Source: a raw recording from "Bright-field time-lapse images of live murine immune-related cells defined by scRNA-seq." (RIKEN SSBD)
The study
Single live mouse cells were filmed in bright field, then isolated by an automated cell picker and profiled by single-cell RNA sequencing, which gave each cell its type. One set covers three cell lines (T cell, leukemia, hematopoietic progenitor), the other primary blood cells.

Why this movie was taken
It is one of many recordings in a collection pairing each cell's images with its sequenced type; it was not chosen for any event. It shows one cell of the T cell line, from the three-line set, imaged as a mixture (inferred from the file name). Greyscale transmitted light, Nikon Ti2-E, 20x objective, one focal plane, no reporter; brightness is optical contrast and depends on focus. 30 frames, 1 min apart, 0 to 29 min. The field is a 32 x 32 µm crop, enlarged 4x (bicubic) to 0.08 µm per pixel, with one fixed contrast; true sampling is 0.32 µm per pixel. The crop appears re-centred on the cell in each frame (inferred), so travel cannot be read. No treatment or control is recorded; medium, temperature and substrate are unknown.

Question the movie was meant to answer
What do the outline, size and internal texture of this cell look like over 29 minutes, and do they change or stay the same?

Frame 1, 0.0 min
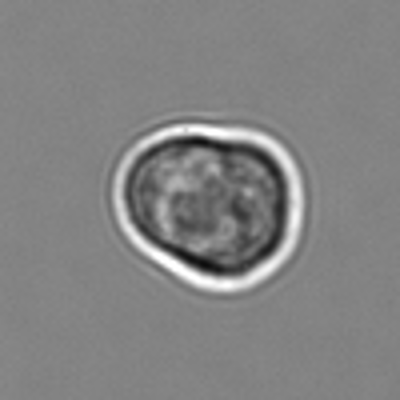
This is a single mouse T-line lymphoblast, a cell that normally grows in suspension. In such cells a large nucleus fills most of the volume, leaving a thin rim of cytoplasm with mitochondria, vesicles and ribosomes. Beneath the membrane, an actomyosin cortex pulls inward against the cell's internal pressure. Even tension rounds the cell, while local differences in contraction, or in membrane-cortex attachment, flatten it, dent it or let it bulge. Ion pumps hold volume steady, so a sudden swelling or shrinkage would point to failing homeostasis or death. With no stimulus recorded, the movie probes baseline behaviour: how far shape, size and internal texture drift in 29 minutes, in a cell whose type comes from its transcriptome.

At the start the cell looks intact and probably alive, with a continuous, sharply refracting edge and no blebs or fragments. It measures roughly 13 by 11 µm and is not a perfect sphere: one flank is flattened and the opposite side carries a shallow dent, suggesting uneven cortical tension or weak substrate contact. No leading lamella or trailing uropod marks it as polarised for crawling. The mottled interior probably mixes chromatin, nucleoli and organelles, but without a label the nuclear boundary cannot be assigned. No condensed chromosome plate or cleavage furrow is evident.

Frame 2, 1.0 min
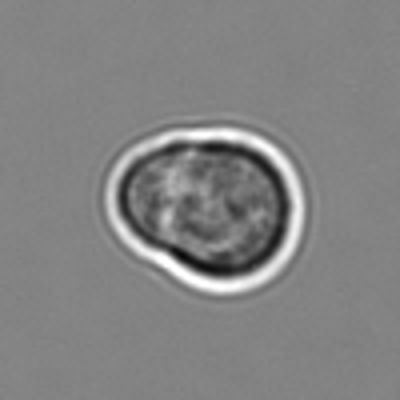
The cell is remodelling its cortex on a one-minute timescale while keeping roughly the same projected size. The flank that was flat has drawn inward into a shallow notch, while the broad dent on the opposite side has shrunk to a small kink nearer the smaller end. Notch and kink now flank that end like a slight waist, and the end bulges a little, making the cell slightly longer and narrower. Myosin II probably pulled harder at the notch, and incompressible cytoplasm moved toward less tense cortex; a small roll of the cell could also change the outline.

The notch is shallow and off-centre, the kink is weaker and not squarely across from it, and there is no chromosome plate, so this does not look like a cleavage furrow. The smooth bulge is too slight to call a bleb or a leading edge.

Inside, the pale streak near the smaller end and the dark patch across from it persist, but finer details, including a small ring-like spot, have changed or vanished. Organelles have probably moved, or shifted through the focal plane. The intact edge and absence of obvious swelling argue against death.

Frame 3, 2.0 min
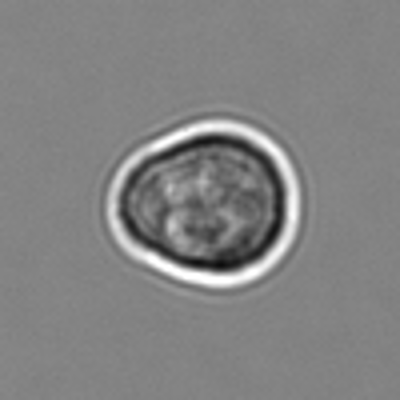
The cortex has largely released the notch within a minute, so the indentation was a transient local contraction or fold rather than a stable structure. That flank is now almost straight, while the opposite flank has lost its kink and flattened into a long, very shallow dip toward the smaller end. The cell has become a blunt egg, slightly shorter but similar in projected area. Part of the change is a turn of the whole cell: its narrow end and its internal pattern have swung round together by roughly 10 to 15 degrees. Tension probably eased at the notch, with cytoplasm redistributed at nearly constant volume, while the turn carried the remaining shape to a new orientation.

The notch's relaxation weakens the furrow reading further, since a cytokinetic ring normally keeps tightening.

The narrow end has lasted for two minutes, which could be weak polarity, but it shows no lamella or uropod. Inside, the pale streak beside it persists, while the dark patch across from it has faded and some of the mottling has rearranged beyond what the turn explains, consistent with organelles or the nucleus shifting or changing focus. Fine lines parallel to the edge are probably diffraction, not a nuclear envelope.

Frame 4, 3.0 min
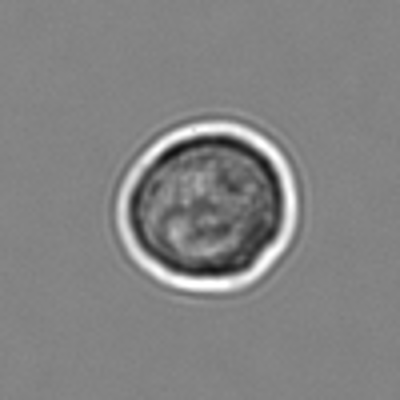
The cell has rounded up. Its narrow end has been drawn into the body, and the long dip on one flank has filled out. Its projected area fell by about 4%. Cortical tension probably became more even, driving cytoplasm back out of the bulge; at constant volume the cell would have grown slightly taller as it rounded, although a focus change could also shrink the outline. This weakens the idea that the narrow end marked lasting polarity; it looks more like a passing bulge.

The rounding is incomplete: a new, small dent has appeared on the previously smooth flank of the broad end, probably a local contraction or membrane fold. A smooth, dark band lies just beneath it. The dent is one-sided and nowhere near a furrow.

Inside, the pale streak, the dark mottling beside it and the central dark area remain roughly in place while finer texture changes. That favours real cortical deformation over a large roll of the whole cell, though a small tilt or turn remains possible. The deeper contents, perhaps including the nucleus, seem to keep their arrangement while the periphery is reshaped. Rounding alone does not indicate mitosis, and no chromosome plate is visible.

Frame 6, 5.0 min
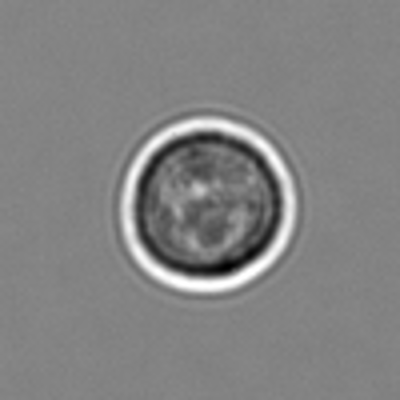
The cortex pushed out and reabsorbed a small bulge within two minutes, leaving the cell almost circular. At 4 min the dent had opened into a straighter flank, and the edge beside it swelled into a broad, blunt bump between two flattened stretches. By 5 min the bump was gone, leaving only slight flattening there. Contraction on either side probably squeezed cytoplasm into a softer patch, then tension evened out. A smooth dark band lay under the bump, apparently poor in organelles, so a shallow bleb is possible: in other cells a bleb's membrane starts without cortex and is pulled back once actin reassembles there [PMC3989058]. The bump never became a rounded, well-separated bleb, and its quick loss fits the repeated, non-committed remodelling seen so far. Projected size stays close to its 3 min value.

The interior has turned by roughly 25 to 30 degrees between 4 and 5 min: a dark patch has shifted around the cell along with the pale patches, and a dark rounded area now lies partly encircled by paler material. The deeper contents therefore do not keep a fixed orientation. They probably turned with the whole cell, though the rounded outline gives too little to tell. The dark area could be nucleus or nucleolus, but focus could also produce it.

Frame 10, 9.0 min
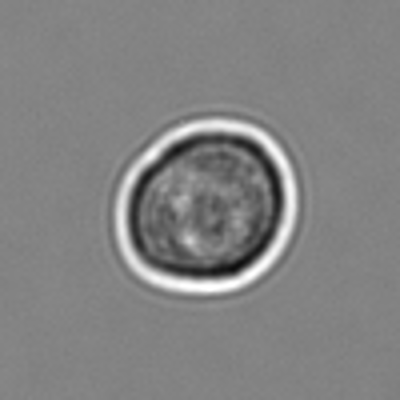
The cortex stayed evenly tense for another minute, then lost its symmetry again, so the rounded state was a brief pause. From 7 min the cell pushed out a broad, blunt end bordered by flattened stretches, and by 9 min a shallow new notch had formed beside it. Local myosin contraction or membrane folding probably made the notch, while cytoplasm filled the softer neighbouring cortex. Between these steps the whole cell rocked: by 8 min the blunt end and the internal pattern had turned the same way, the contents by about 20 degrees, and by 9 min both had turned back by a similar amount. The end's apparent shift along the side at 8 min was therefore mostly this turn, not tension travelling through the cortex.

Projected area rose by about 6% from 5 to 9 min as the cell lost its roundness. Flattening at constant volume could do this, since a near-sphere covers less area than an irregular cell; swelling or a focus shift cannot be excluded from one plane. The notch is one-sided and the end lacks a lamella, so neither division nor established crawling polarity is supported.

Inside, the dark rounded area with its pale partial border persisted from 5 to 8 min, turning with the cell. This makes a real structure, perhaps nuclear, more likely than a passing focus effect. By 9 min it is fainter and its border is broken up, so it may have tilted or left the focal plane.

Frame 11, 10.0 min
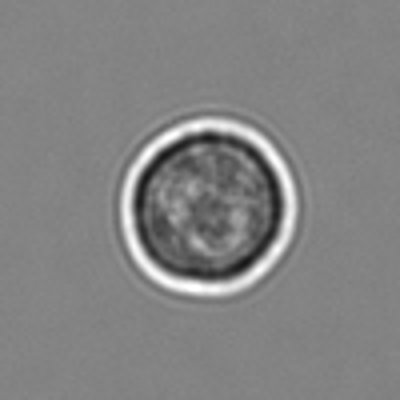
The cortex has evened out its tension again, erasing the notch within a minute and drawing the blunt end back into a nearly circular body. Projected area fell by about 3%, part of the gain made as the cell deformed, so cytoplasm was probably redistributed in depth rather than lost. This is the third notch or dent to open within a minute or two, as expected of brief myosin pulses or membrane folds, and it gives no support to a division furrow. Rounding is still incomplete: the flank across from the lost notch keeps a slight flattening, so tension there may remain uneven, although a small tilt could also alter the outline.

The dark rounded area and its pale, crescent-like border are clearer again, in much the same part of the cell but turned by about 15 to 20 degrees, opposite to the swing of the minute before. Its fading at 9 min was therefore probably a brief tilt or focus shift, not lasting displacement. Its return strengthens the case for a persistent internal structure, possibly nuclear, while some of the surrounding mottling keeps rearranging.

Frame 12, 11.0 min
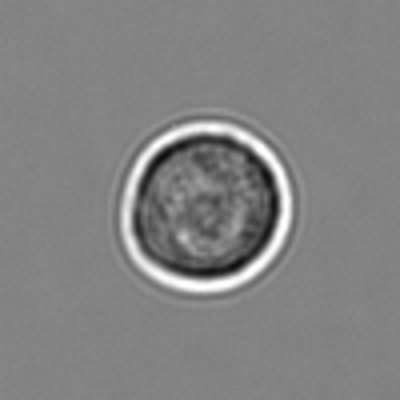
The whole cell has turned by roughly 15 to 20 degrees within a minute, back the other way, with little new deformation of its cortex. The internal pattern and the outline swung in the same direction. The slight flattening with a faint shoulder that now lies further round one side is therefore probably an earlier flattened stretch carried there by the turn and slightly deepened, rather than tension jumping to a new site. The flank still flattened at 10 min has filled out, and a blunt corner remains where straighter stretches meet; small local changes in myosin pull or membrane folding could explain these. The turn could come from the cell's own shape changes, thermal tumbling or movement of the medium, none of which the movie separates.

The outline is about 5% smaller, too little to separate volume loss from deformation in depth or a focus shift, and the edge remains intact.

The central dark area and its pale crescent persist, supporting a lasting internal structure. The crescent's brightest spot has moved round, mostly as the turn predicts, and a small paler spot now shows within the dark area. Pale patches elsewhere have dimmed, so organelles may have moved, or the contents tilted slightly. Nothing resembles a chromosome plate or a furrow.

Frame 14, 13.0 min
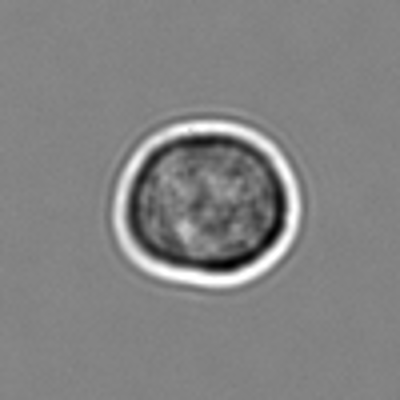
The cortex held a nearly even tension for about a minute, then lost it quickly. At 12 min the cell was almost circular, with only a blunt corner left on one side. By 13 min it had widened along one axis and shortened slightly along the other, and one long flank had sunk into a shallow dent beside a low bulge. A local myosin pulse or membrane fold probably pulled that flank in while cytoplasm spread sideways, though a tilt of an irregular cell could also contribute. The outline is a few percent larger than at 11 min, roughly undoing the earlier decrease. That favours deformation in depth or a focus shift over lasting volume loss. The dent is one-sided, so it does not suggest a furrow.

Inside, the dark central area persists but is more diffuse, and its pale crescent has broken up. A bright patch remains at one end, close to where it was at 11 min, after appearing as a streak at 12 min. The structure probably endures while tilting or crossing the focal plane.

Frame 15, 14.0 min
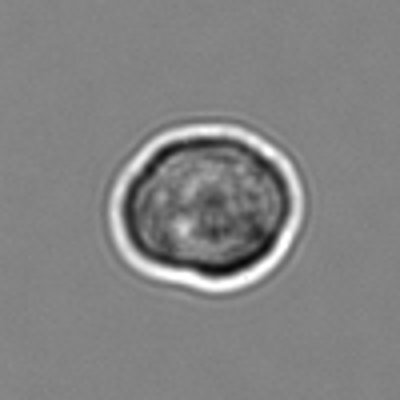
The cortex is now pulling in at several places at once, so the cell has gone from nearly round to a lobed outline in two minutes. The dent seen at 13 min has deepened in the same spot into a distinct notch, and the bulge beside it is more pronounced. On the opposite side the edge has sunk into a shallow dent, and a second stretch there has flattened. Separate patches of myosin contraction or membrane folding probably did this, pushing cytoplasm into the softer cortex between them. The cell is wider and its projected area has risen by about 3% more, to roughly 9% above its 12 min value. It grew as it became less round, so flattening at constant volume explains this more simply than swelling, though height was not recorded. Although indentations now lie on both sides, they are unequal and not squarely opposed, and no chromosome plate is visible, so a furrow remains unlikely.

The bright internal patch has kept its position and become more compact, while the central dark area is clearer again, with a pale strip along one side. This favours local cortical deformation over a large roll, and supports a lasting internal structure.

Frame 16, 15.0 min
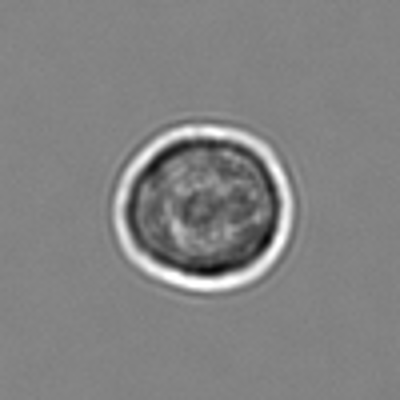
The cortex has released several indentations within a minute, and the cell has drawn back to a compact, still slightly oval body. The notch that deepened from 13 to 14 min is now only a slight flattening, the dent across from it has opened into a gently straightened flank, and the bulge beside the notch has merged into the curve. The release was faster than the two-minute build-up, as expected if local myosin pulls ended or membrane folds opened, and it again argues against a furrow.

The cell shortened by about 1 µm along its long axis with little change across it, so its projected area fell by about 8%. At constant volume it would have become taller as it rounded. True water loss or a focus shift cannot be excluded, but the edge is intact and the outline smooth.

The interior changed more in this minute than the outline would suggest, and no in-plane turn lines it up with 14 min, so tilt or focus shift probably contributed. It resembles 13 min better: the bright patch has lengthened into a streak near its former place, beside a clearer dark rounded area with a paler middle. The internal structure therefore probably persists; whether it is nuclear remains unproven.

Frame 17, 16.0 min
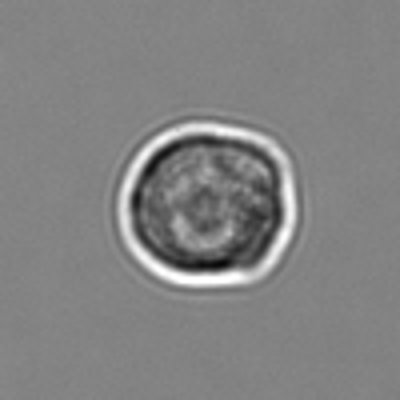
The cortex has lost its near-even tension again, this time along one side only. Within a minute that side has become angular, with flattened stretches meeting at blunt corners, while the opposite half has stayed smoothly curved and the slight flattening left there at 15 min has filled out. Neighbouring patches of myosin contraction probably straightened the edge and squeezed cytoplasm into the corners between them; a slight tilt could contribute. At the sharpest corner the dark inner rim is interrupted and the contents look smooth and grey, perhaps an organelle-poor bulge starting, though edge optics could do the same and it is too small to call a bleb. Projected area is about unchanged, so the decrease at 15 min has not continued, which argues against progressive water loss.

The dark central area and its paler middle persist, and the streak beside it now belongs to a fuller crescent curving around it. Contents near the angular side have rearranged more, including the breakup of a second dark patch, consistent with local deformation there.

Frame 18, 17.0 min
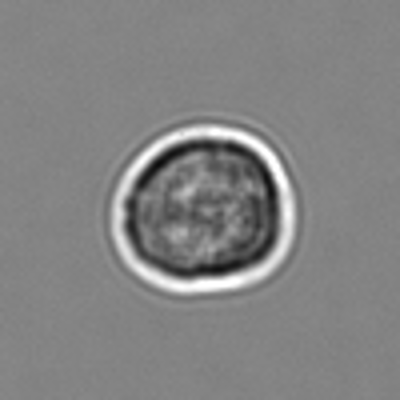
The cortex has relaxed along the angular side and shifted its unevenness to the opposite half. Within a minute the flattened stretches there merged into a smooth curve and the sharpest corner was drawn in, with its dark inner rim restored. The organelle-poor bulge I suggested at 16 min therefore did not develop; it was at most a brief protrusion, or edge optics.

Meanwhile the formerly round half has straightened along one flank and pushed out a blunt shoulder beside it, where the inner rim is now uneven. A very shallow dip has also formed on an adjoining side. Myosin tension probably fell at one site and rose at another, moving cytoplasm across the cell, though a roll could carry a corner round similarly. Projected area is similar or slightly larger, within the earlier range.

Inside, the crescent has broken into separate pale patches and the dark centre is less distinct. Such widespread rearrangement makes some tilt or focus shift likely, alongside cortical deformation.

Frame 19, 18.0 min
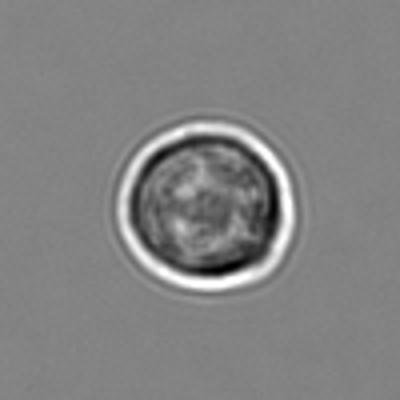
The cortex has evened out its tension over most of its surface, drawing the blunt shoulder and its straightened flank back into a nearly round body within a minute. The shallow dip on the adjoining side has also filled out, and the dark inner rim is continuous again where the shoulder was. Myosin pull there probably relaxed or became balanced by its neighbours. Rounding is incomplete: a small corner has sharpened again close to the site of the 16 min corner, beside a short flattened stretch, and a dark arc sets its contents off from the interior. A weak patch of cortex there may have pushed out twice, perhaps as a very small bleb, though edge optics could look similar.

The cell narrowed along its longer axis with little change across it, lowering projected area by about 2%, less than at 15 min. Such repeated, reversible decreases on rounding fit a change in height at constant volume better than progressive water loss.

Inside, two pale patches flanking the centre have kept their places, while the dark area is clearer and partly ringed by pale material. This argues against a large roll carrying the shoulder away, and suggests that its blurring at 17 min was a slight tilt or focus shift.

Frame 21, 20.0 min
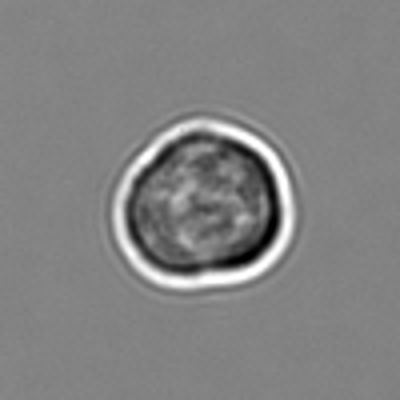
The cortex stayed nearly even for one more minute, then tightened at several separate places, leaving the cell a rounded triangle. At 19 min the small corner left at 18 min had smoothed away, but a new blunt corner had appeared elsewhere. By 20 min that corner was still prominent, one flank beside it had sunk into a shallow dip, and a small notch had formed on the far side, where the dark inner rim thins. Local myosin contraction or membrane folding probably drew these sites in, with cytoplasm filling the lobes between them. Projected area, at its smallest in the movie so far at 19 min, rose by about 6% as the cell deformed. That again fits a change in height, and it stays within the earlier range, so swelling is not indicated. The two indentations are unequal and not squarely opposed, which argues against a furrow.

The contents turned by about 20 degrees between 19 and 20 min. Pale patches still flank the centre but have swung round it together, one thinning to a streak, and the dark area has broken into smaller pieces. The outline turned less, its corner by only about 10 degrees, so the cell probably turned while its cortex was being reshaped, or its contents turned somewhat within it.

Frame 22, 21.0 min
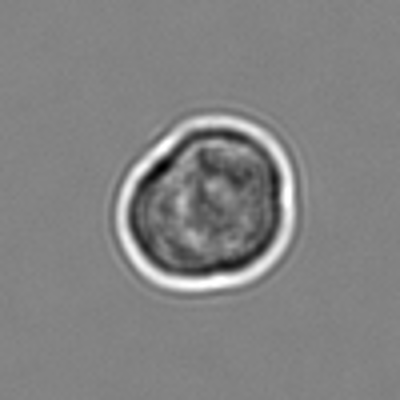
The cortex has kept pulling in at the flank that began to sink at 20 min, while releasing the sharp corner beside it. Within a minute that dip has deepened and its dark inner rim has thickened, and the corner has broadened into a rounded lobe. Sustained local myosin contraction or a membrane fold probably holds the dip, with cytoplasm filling the softer lobe next to it. The far-side notch remains, but is shallower and slightly displaced, and its inner rim is fuller again. A third, very slight dent has appeared on another side. These sites are unequal and spaced around the cell, not squarely opposed, so they do not form a furrow. Projected area is about unchanged.

Inside, two pale patches nearest the dip's side of the centre have kept their places, which argues against a large roll. The pale patch across from them has faded, and a dark, bent band now shows beneath the broadened lobe, so contents there probably shifted or moved through focus.

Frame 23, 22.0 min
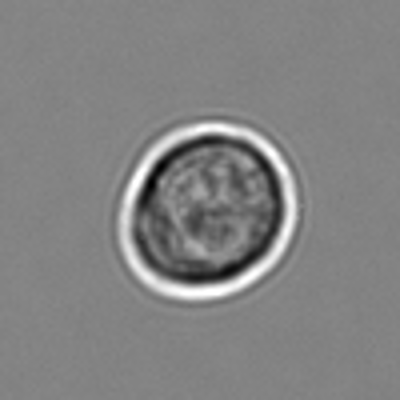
The cortex has released most of its indentations together, so the lobed outline has relaxed within a minute into a smooth, slightly oval body. The deep dip has filled out, ending about two minutes of inward pull, and the two smaller dents have opened, one leaving a gently straightened flank. Local myosin contraction probably subsided or membrane folds opened, letting cytoplasm refill these sites. The inner rim is still thick near the former dip, perhaps from residual curvature or edge optics. Projected area is about unchanged, and the reversal again argues against a furrow.

Inside, the pale patch nearest the small dent keeps roughly its place but now continues into a thin, curved line. This line separates a darker central area from a narrow strip of contents beside the edge. It could be part of a nuclear border, but this is unproven without a label. The bent dark band beneath the old lobe has broken into patches, so some tilt or focus shift probably accompanied the cortical relaxation.

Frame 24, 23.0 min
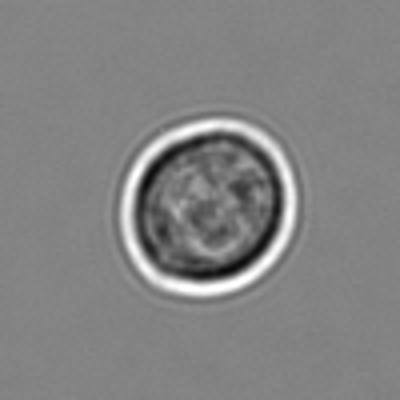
The cortex has stayed close to even tension for another minute, with only small adjustments. The gently straightened flank left at 22 min has filled out, while the flank across from it has flattened slightly and a low, blunt corner has formed at one end of the cell. Myosin pull probably eased at one site and rose weakly at another, though a slight tilt could do the same. The dark inner rim is now nearly uniform, including beside the former dip, so its earlier thickening there probably reflected residual curvature. Projected area is unchanged.

Inside, the pale line has broken up along its straighter part, but its end now curves on around the dark central area as a cup. The narrow strip of contents outside it keeps its place, which argues against a large roll. A curved border enclosing darker material fits a nuclear edge better than a straight line did, but organelles gathered around the nucleus, or focus, could also produce it. A dark patch on the far side has become more compact, without resembling a chromosome plate.

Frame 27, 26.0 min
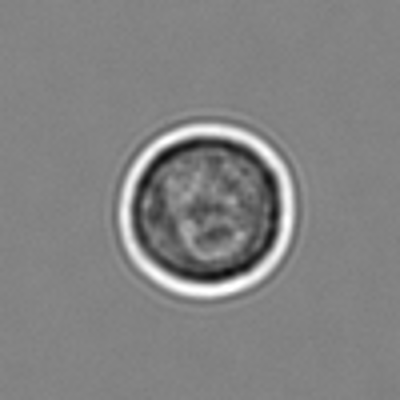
The cortex has kept its tension nearly even for three more minutes, one of the longest calm spells so far. The flattened flank and low corner left at 23 min eased by 24 min, and the cell was almost circular by 25 min. Myosin pull has probably become weaker or better balanced around the cell. The calm is not complete: by 26 min a faint corner and a short flattened stretch have appeared on one side. Projected area is about 2% smaller, as on earlier roundings, and gives no sign of swelling or progressive shrinkage.

The cell still rocked while its shape was calm. Between 23 and 24 min the outline and the contents turned together by about 15 degrees, carrying the pale cup with them, and by 26 min the cup was back in nearly the same place, around a distinct dark oval. The cup therefore moves with the cell and survives the turn, which supports a lasting structure, perhaps a nuclear lobe or a nucleolus with its surroundings, though this is unproven. The compact dark patch on the far side turned with the rest at 24 min, then faded and broke up, so it was probably organelles or material passing through focus. Rounding without a chromosome plate does not indicate mitosis.

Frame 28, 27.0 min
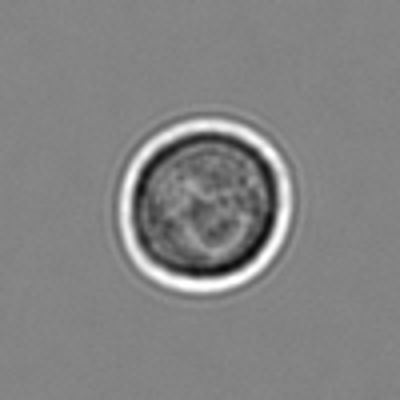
The cortex has extended its calm spell, making only small adjustments, but the whole cell has turned by about 18 degrees within the minute. The internal pattern and the faint irregularities of the outline swung by the same amount. The short flattened stretch seen at 26 min has been smoothed into the curve, and another flank has straightened gently, leaving the cell a very slightly blunt oval. Myosin pull probably eased at one site and rose weakly at another, with the turn adding to the change. Projected area is about 1% smaller, within the earlier range, and the edge is intact. Turning without much deformation suggests that this motion does not depend on strong cortical contraction; thermal tumbling or slight movement of the medium could produce it.

Inside, the pale cup persists and has turned with the cell, so it is part of the cell's contents rather than an effect fixed in the optics. The pale strip that closed off the dark oval has disappeared, so the cup now opens onto the dark central area, and the oval has broken into small dark spots. The closed oval may therefore have been a passing focal view rather than a discrete body such as a nucleolus, which weakens that suggestion from 26 min. The cup itself could still be part of a nuclear border, or organelles beside it.

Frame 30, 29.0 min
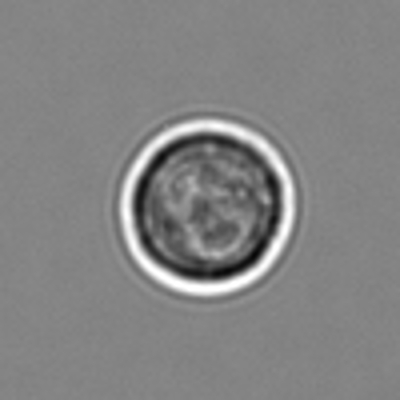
The cortex has kept its tension nearly even to the end, making this calm spell the longest in the movie. The straight flank filled out by 28 min, while a neighbouring stretch flattened beside a faint corner. By 29 min the outline was almost circular, the roundest of the movie. Projected area is about 2% larger than at 27 min, so this rounding did not shrink the outline as some earlier ones did. Slight settling in height or a focus shift is likelier than swelling. The contents swung back by about 12 degrees by 28 min and slightly the other way by 29 min, so the rocking continued to the end.

Inside, the pale cup persists, and the small dark spots within it have merged again into one dark patch. Its return weakens my 27 min view that the oval was only a passing focal view, though its identity remains unproven.

Over 29 minutes, this cell probably redistributed cytoplasm through brief, local cortical contractions at nearly constant size, while turning back and forth as a whole. Its outline and fine texture changed repeatedly, without visible division, sustained polarity or death.

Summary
The actomyosin cortex of this T-line cell probably sets its shape by pulling against internal pressure. Even tension rounds the cell; local contraction or membrane folding dents it and sends cytoplasm into softer neighbouring regions. No reporter shows this directly. The cell also rocks: in several minutes its contents, and usually its outline, turn together by about 10 to 30 degrees in the image plane, then often turn back. Some apparent shifts of dents and much of the internal rearrangement come from this.

The cell began as a dented, blunt oval (0 min), gained and lost a flank notch (1 to 2 min), and rounded by 5 min. A blunt end and new notch formed by 9 min and were gone at 10 min. The next deformations were a dent from 13 min that became a lobed outline at 14 min and largely relaxed at 15 min, corners at 16 to 18 min, then dents that built up at 20 to 21 min and opened at 22 min. The cortex then calmed, ending almost circular at 29 min. The edge remained intact, with no visible division, sustained polarity or death.

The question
The movie answers the question clearly for outline and projected size, and only partly for texture. The outline changes repeatedly and reversibly: compare the lobed cell at 14 and 21 min with the rounder cell at 15, 22 and 29 min. The cell is about 13.5 by 11 µm at 0 min and about 12 µm across at 29 min. Projected area varies between about 105 and 117 µm², within 6% of its mean, without a lasting trend. It tends to rise when the cell deforms and fall when it rounds, as expected if height changes at constant volume, but height was not recorded. Fine texture changes almost every minute, partly because the cell turns; the broader pattern lasts. A dark central area with a pale border recurs from 5 min and forms a cup from 23 to 29 min, in an orientation within about 20 degrees of the earlier one. One focal plane cannot separate the remaining organelle movement from tilt or defocus.

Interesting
1. The cortex forms unequal dents that usually open within one to two minutes (13 to 15 and 20 to 22 min). They could be myosin pulses or membrane folds; in suspended fibroblasts, cortical myosin forces do deform the rounded cell [PMC4275901]. I am confident that the dents reverse, less so about the cause. Imaging labelled myosin and membrane, with and without a myosin inhibitor, would separate these.

2. The outline is calmer from 22 min than before, changing about half as much per minute. Contractility could have fallen, or the cell could have lost weak adhesion, cooled or responded to light. Rocking continued (about 18 degrees at 27 min), so the cell had not simply become fixed in place. Another cell of the same line in this dataset changed outline about three times as much per minute, so this one is quiet, not typical. Confidence in a cause is low. Longer recordings of many cells, with controlled temperature, light dose and coating, would test this.

3. The cell rocks but shows much the same face from 5 min to the end. By a rough estimate, thermal tumbling would turn a free 12 µm sphere in water by some 20 degrees a minute, enough to explain single steps, but free turning should accumulate. A weak contact with the dish may therefore hold it, which is a guess. Cells on adhesive and non-adhesive coatings would test it.

4. The pale border and dark centre survive cortical remodelling and turn with the cell, so a lasting structure is likely. It could be a nuclear edge or nearby organelles. Live DNA, nuclear-envelope and mitochondrial labels in a z-stack would identify it.

